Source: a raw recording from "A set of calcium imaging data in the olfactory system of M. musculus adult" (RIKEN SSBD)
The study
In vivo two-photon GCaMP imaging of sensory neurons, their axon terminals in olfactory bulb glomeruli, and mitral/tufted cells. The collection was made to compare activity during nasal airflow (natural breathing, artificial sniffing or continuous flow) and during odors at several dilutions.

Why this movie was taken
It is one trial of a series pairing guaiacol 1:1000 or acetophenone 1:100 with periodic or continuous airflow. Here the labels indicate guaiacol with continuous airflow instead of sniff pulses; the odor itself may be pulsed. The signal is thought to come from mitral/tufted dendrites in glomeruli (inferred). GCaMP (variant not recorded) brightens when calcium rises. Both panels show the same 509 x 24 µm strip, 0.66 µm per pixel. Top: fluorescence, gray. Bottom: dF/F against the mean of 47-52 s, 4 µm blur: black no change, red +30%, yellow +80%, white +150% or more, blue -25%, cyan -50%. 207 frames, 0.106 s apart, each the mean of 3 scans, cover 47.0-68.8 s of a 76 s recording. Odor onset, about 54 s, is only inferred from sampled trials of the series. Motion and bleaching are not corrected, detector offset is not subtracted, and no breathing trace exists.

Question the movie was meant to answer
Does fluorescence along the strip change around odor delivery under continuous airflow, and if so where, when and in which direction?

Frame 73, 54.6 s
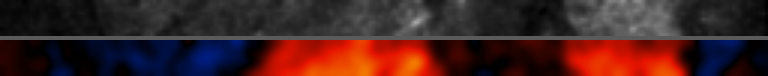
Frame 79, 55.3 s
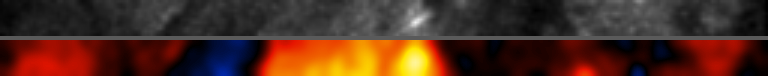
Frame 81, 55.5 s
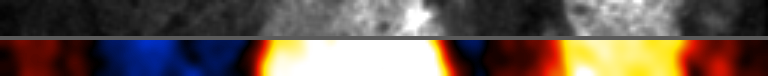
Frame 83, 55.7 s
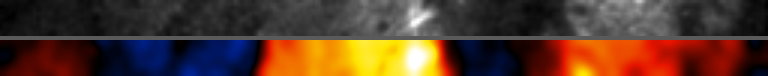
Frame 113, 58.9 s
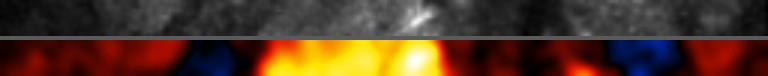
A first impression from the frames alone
A subcompartment of the adapting glomerulus stays active between bursts. The notes treat the brightest glomerulus as one unit that adapts and returns to its mean between bursts. A spot roughly 10-20 µm wide at its mid-strip-facing edge does not. It is among the strongest points in the 55.0 and 55.5 s frames, and it is still clearly raised (about 30-50% by the display scale) at 56.3, 56.9, 57.6, 58.1, 58.7, 58.9 and 59.4 s. It is weaker but still positive at 60.0 and 60.7 s, when the rest of the glomerulus is at or below its mean. Strong electrical coupling should equalise tufts within one glomerulus, so this could be a dendrite of a different cell type, a process passing through, or a neighbouring glomerulus overlapping at the edge. It resembles the mid-strip streak, which also holds calcium between bursts. Those cell identities are guesses.

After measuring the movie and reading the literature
Less-adapting patch at an adapting glomerulus's edge
In one imaged strip of mouse olfactory bulb, a corner patch at least 13 micrometres wide faded less than the rest of its glomerulus during repeated odor pulses in all 6 of 6 trials opened; its source, perhaps an overlapping neighbour, is not identified.

The decisive test, whether the patch belongs to this glomerulus, cannot be run: it needs a wider field, a z stack or labelled cells. What follows concerns one patch in one field, seen in six trials.

The brightest glomerulus responds strongly to the first guaiacol pulse and then weakens. A small patch at its lower left corner weakens less. In the main movie it stayed above rest and above its neighbours in 8 of 8 gaps between pulses, at about 9.5 units, where equal patches farther right averaged 2.3 below rest. The patch is dimmer at rest, which inflates percentages, but absolute change shows the same. In-plane motion was zero and simulated shifts gave at most 1.7 units. No pixel in the patch was clipped.

The first reader's stress on activity between bursts needs narrowing. A raised level held in 24 of 25 gaps across three guaiacol trials but in only 5 of 24 under acetophenone. What repeats in 6 of 6 trials is weaker adaptation: of 72 overlapping patches, this one always kept the largest share of its first response (0.69-0.99 with guaiacol, 0.37-0.40 with acetophenone). Under acetophenone the rest of the glomerulus almost stops pulsing while the patch continues.

The maps then show a compact island about 13 µm wide, brightest on the last scanned row, so its real size is unknown. A faint second maximum lies just outside the glomerulus and follows the patch closely (correlation 0.90-0.96, 6 of 6). I read this as the edge of another unit below the strip or within the optical section, at about 50%.

Evidence against that reading is real. The outside maximum is shallow. Under acetophenone the interior shares the patch's timing, so timing cannot separate sources there. In two trials the outside patch lags the spot. The patch also shares the glomerulus's early response, and its trace correlates with the adjacent interior at 0.86-0.96 in guaiacol. A dendrite or tufted cell of the same glomerulus therefore remains a strong rival. Light from the mid-strip territory is unlikely: the patch lags it by 58-124 ms in every trial, across a dark gap.

Frame averaging and smoothing act equally along the strip and cannot produce this difference. Merging of depths in the optical section could, and is the favoured account.

The source paper was not available, and the record does not mention the patch. The nearest paper opened reports microdomains with distinct odor responses in about 5% of normal mouse glomeruli (PMC6265328); sister tufted cells also differ in timing (PMC6597857). What remains is one patch that differs in adaptation rather than odor tuning. The argument from electrical coupling was not tested. In practice, one average over this glomerulus may mix two sources.

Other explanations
1. One M/T branch or external tufted cell of the same glomerulus with its own dynamics. For: compact; shares the initial response; correlation with the interior 0.86-0.96 in guaiacol. Against: matching outside patch; correlation only 0.66-0.67 in acetophenone. About 30%.

2. Microdomain from mixed receptor input. For: contiguous, at the edge. Against: about 5% of glomeruli in normal mice; only two odors here. About 12%.

3. Unlabelled-class or passing process (for example a dendrite crossing to another glomerulus). For: outside patch 20 µm away. Against: no continuous process visible. About 4%.

4. Light from mid-strip territory or streak. For: adding mid to the bulk raises R2 from 0.48-0.69 to 0.74-0.90. Against: the spot lags mid by 58-70 ms in guaiacol and 112-124 ms in acetophenone (6 of 6), and the gap between is dark, ΔF 0.2-2. About 2%.

5. Artefact: small denominator, motion, saturation, slow indicator decay. Against: absolute ΔF, 0 px shift, no clipping, return to rest between acetophenone pulses. About 2%. Slow axial movement of a structure below the plane is not excluded by in-plane registration, but would have to recur with each odor pulse.

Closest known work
NEAREST OPENED: PMC6265328 (passages). Two-photon imaging of sensory axons: contiguous microdomains with distinct odor responses inside one anatomical glomerulus, 24.7% in OMP-null and about 4.8% in OMP heterozygous and wild-type mice, from mixed receptor innervation. Same: contiguous subregion with its own responses. Differs: axons, odor tuning, genetically identified cause. What is left: the difference here is in adaptation during a pulse train, in presumed M/T dendrites, in one patch.

PMC6597857 (passages): sister superficial tufted cells of one glomerulus differ in onset latency (SD 45 ms) and in duration. Differs: somata, single-inhalation transients.

PMC5890244 (passages): sister M/T cells of the M72 glomerulus have diverse timing. Differs: spikes, first sniff only, to avoid adaptation.

PMC8059884 (passages): glomerulus-specific adapting, facilitating and suppressive responses over repeated inhalations. Differs: whole-glomerulus regions.

PMC8270923 (passages): two sensitivity profiles within single Xenopus glomeruli. Differs: species, axons.

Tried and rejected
Whole-frame phase correlation gave false shifts of about 235 px and was replaced by a restricted search. A scaled bulk trace explains R2 0.48-0.69; adding mid 0.74-0.90; adding the right-hand region 0.88-0.92, so a mixture of visible traces fits fairly well, though without a spatial route. Subtracting 0.7 x the interior leaves pulses in all six movies, but 0.7 was chosen, not measured. My earlier use of phase agreement in acetophenone as evidence for the outside patch was withdrawn, because the interior has the same phase there. Movie 55's baseline contains airflow pulses, so its trough values are less clean. The 72 ranked patches overlap and are not independent; the spot was chosen before ranking, by the first reader's note and the maps. Processing: each frame averages 3 scans (0.106 s) and was smoothed and 8-bit coded. This blurs size and timing, so lags below about 20 ms are weak, but it acts equally along the strip and cannot make one patch adapt less in six movies. The strip crop does cut the patch, and the optical section may merge two depths: that projection is the leading explanation.

